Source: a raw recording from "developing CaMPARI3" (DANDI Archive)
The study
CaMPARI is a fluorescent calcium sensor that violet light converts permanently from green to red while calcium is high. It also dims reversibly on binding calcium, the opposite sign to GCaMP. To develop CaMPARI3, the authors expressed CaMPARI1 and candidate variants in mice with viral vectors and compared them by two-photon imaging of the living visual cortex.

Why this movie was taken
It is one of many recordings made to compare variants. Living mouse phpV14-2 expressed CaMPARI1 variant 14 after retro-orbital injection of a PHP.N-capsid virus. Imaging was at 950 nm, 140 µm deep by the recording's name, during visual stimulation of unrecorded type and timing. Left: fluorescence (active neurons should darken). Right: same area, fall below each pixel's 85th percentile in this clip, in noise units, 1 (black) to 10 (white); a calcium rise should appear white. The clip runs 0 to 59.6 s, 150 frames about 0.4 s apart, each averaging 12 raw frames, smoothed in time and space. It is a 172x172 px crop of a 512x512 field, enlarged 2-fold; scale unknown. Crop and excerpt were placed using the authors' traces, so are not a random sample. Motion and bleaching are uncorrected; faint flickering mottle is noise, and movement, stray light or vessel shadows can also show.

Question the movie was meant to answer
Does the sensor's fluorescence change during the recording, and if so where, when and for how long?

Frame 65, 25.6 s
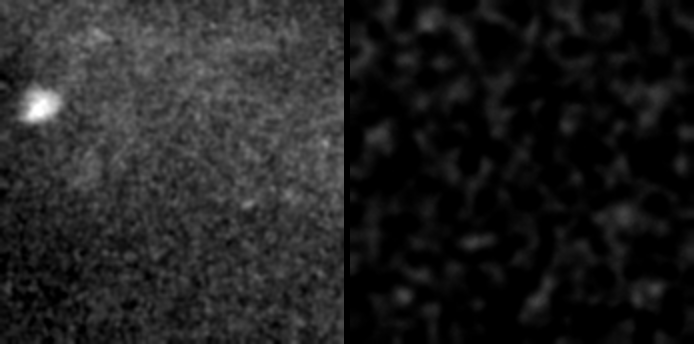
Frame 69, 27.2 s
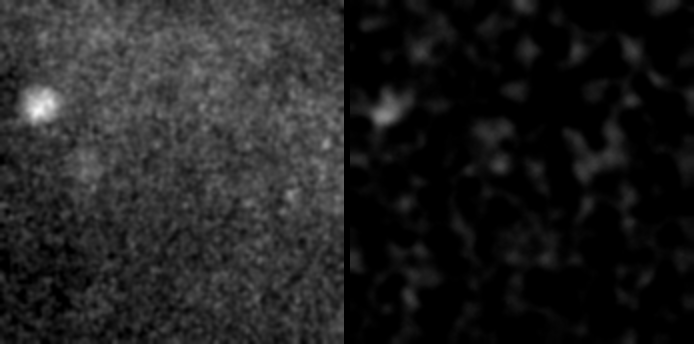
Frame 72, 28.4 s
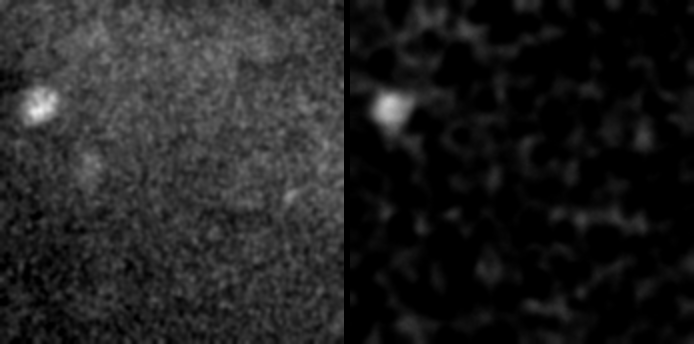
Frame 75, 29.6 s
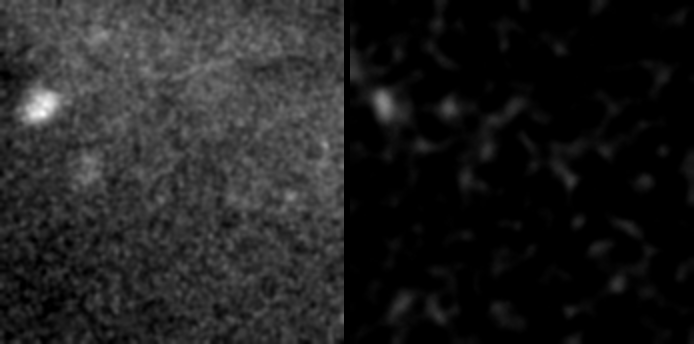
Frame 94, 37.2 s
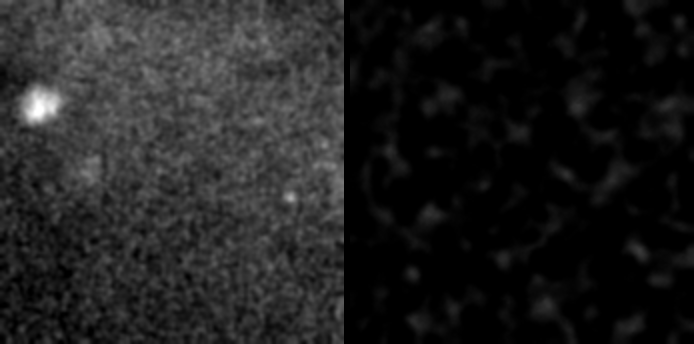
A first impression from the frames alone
Abrupt, cell-confined and reversible loss of about a quarter of the sensor fluorescence. Seen: between about 26.8 and 28.4 s a patch appears over the bright object in the drop map and grows to cover almost all of it. It is the strongest patch in the clip. The faint neighbouring patch keeps its brightness and the neuropil stays near noise. The object nears its usual brightness by 33.6 s. Known: CaMPARI dims reversibly on binding calcium. Inference: a spike train in one cell gives fast loss and slow recovery, which would make variant 14 usable as a reversible indicator in vivo. A slight focal shift is not excluded, because a bright compact object is the most sensitive to one.

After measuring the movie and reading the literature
One mouse neuron briefly dims by a quarter
In a living mouse's visual cortex, the light from one bright cell carrying a calcium sensor fell by about a quarter within roughly a second and recovered in stages over about nine seconds while its surroundings did not dim, most likely the sensor's normal response to a rise in calcium in that cell.

What cannot be tested comes first: there are no spikes, stimulus times, second colour or calcium-insensitive control, and no axial scan of this cell. The dimming is seen; its cause is inferred.

CaMPARI is built to mark active neurons by changing colour, but its green form also darkens while calcium is bound. Between 26.4 and 27.6 s the only bright soma in the crop lost a quarter of its background-subtracted light, bottoming at 0.73 of baseline at 28.4 s. Background regions of the same shape, in the same frames, fell by at most a fifth as much. The ring barely changed and the faint neighbour did not dim. Half the loss was recovered in about 1.2 s, followed by a shelf and baseline at about 36 s. A later dip at 55 s mostly disappears once drift and field changes are removed; the first does not.

Could the tissue have moved? The soma did not widen, and contrast elsewhere did not fall, although a blur strong enough to dim the soma by a quarter would have halved it. Yet contrast and soma brightness do correlate over the clip (r = 0.33), and the spatial fit alone separates dimming from blur poorly. Pure axial movement was not simulated; I give movement about 10%. Smoothing and averaging cannot make one soma dim, but picking clips for their dips inflates size and frequency.

Elsewhere, 7 of 11 regions in 4 of 5 movies show drops beyond every background region; 4 of the 7 are at least 19%. Variant 12 did not pass. In another plane of the same mouse, 3 of 4 cells dim every 8.0 s. This survives removing neuropil, though neuropil shares the rhythm. Gratings of 4 s with 4 s of gray, eight directions, five times, would fill 9600 of the 9640 frames, a design published for CaMPARI. Those cells probably respond to gratings.

The present cell does not follow that rhythm, and its dip begins when those cells would be bright. Neither a visual response nor a spike train is shown; a spontaneous calcium rise fits as well.

The biology is known. PMC9871923 reports decreases in green fluorescence in mouse visual cortex neurons at 950 nm during gratings, with a median peak response near 10% for CaMPARI1. No paper on CaMPARI3 or variant 14 was found. What remains is an ordinary example of the sensor working in an unpublished variant.

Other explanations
1. Axial movement or focus change, about 10%. For: a bright compact soma is sensitive to it; a blur term of 0.62 fits the dip, though 0.56 also fits the late frames; field contrast and soma correlate over the clip (r = 0.33); with a template from the quiet frames the contrast fell to 0.90 (sd 0.05), a biased test. Against: the leave-out contrast did not fall and removing it leaves the whole step. Controls: 25% loss needs a blur of sigma 4 px, fitted as 2.1; a 4 px lateral shift gives 18% loss and is read as 3.4 px. However, the blur control is itself explained 69% by gain alone, so the spatial fit is weak against blur; the field-contrast test carries the weight. Pure axial shift was not simulated.
2. Global light, bleaching or vessel shadow, about 2%. Against: far field and ring change under 1% and the cell is back by 36 s. For the late dip (upper level 1.01, 1.00, 0.96 by thirds) drift is likely part of it.
3. Display, noise or frame artefact, about 1%. Against: 15 sd of the same-shape null; frame differences 3.5-4.1 with no repeats or jumps. Averaging 12 raw frames and 0.4 s smoothing can slow and shallow a dip but not create one in one soma. The 85th-percentile reference could exaggerate depth, so the pre-event median was used too. Choosing the excerpt for its dip inflates apparent size and frequency.
4. A real non-calcium change such as pH, about 2%. Not testable.

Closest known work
Nearest, PMC9871923 (passages opened): CaMPARI1 and CaMPARI2 in mouse V1, 950 nm, 30 Hz, lightly anesthetized. Green fluorescence decreases during gratings in some neurons; median peak response -0.105 for CaMPARI1 and -0.072 for CaMPARI2; the Fig. 4A caption says example traces are shown (figure not seen). Same: sensor family, sign, cortex, wavelength and single-cell dips. Differs: local injection, parent sensors rather than variant 14, group statistics rather than this event. PMC6202339 (passages opened): CaMPARI2 in mouse V1 at 950 nm, fluorescence changes of example cells in Fig. 4b by caption; CaMPARI1 described as having slow calcium unbinding. Fosque et al. 2015 is cited in PMC9871923 for the same decrease; the search did not return it and it was not opened. PMC6079023 and PMC5918796 (not opened; titles and openings only): other inverse-response calcium indicators. Left as new: only that an unpublished variant (14), delivered systemically, shows the same behaviour.

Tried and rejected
An 8 s rhythm in the main cell: absent (p = 0.42; folded amplitude about 0.02).
An earlier statement that all five other movies repeat the effect was dropped: the strongest variant-12 region (0.57 of a faint baseline) gives a step of 14.6, below the largest background step of 16.9. Also below their nulls: 5d, V9b and the variant-12 process.
The late 55 s dip as a second calcium event: dropped.
The first registration run failed on a library argument and was redone by direct search, which gave -0.3 px in y in the fall. The regression on far field and ring gave an unphysical negative far-field weight. Half-fall times of a check use an early baseline and are not used. The trough-phase column of a check has a sign error; the folded bins of a check place troughs at about 5-7 s of each cycle.
Against the 8 s reading in the other field: neuropil shares the rhythm (0.20-0.48 of its variance), fell by up to 4.5% with the first large drops, and correlates with the three cells at about 0.6-0.7, so shared movement or light is not excluded; the fourth cell does not follow.

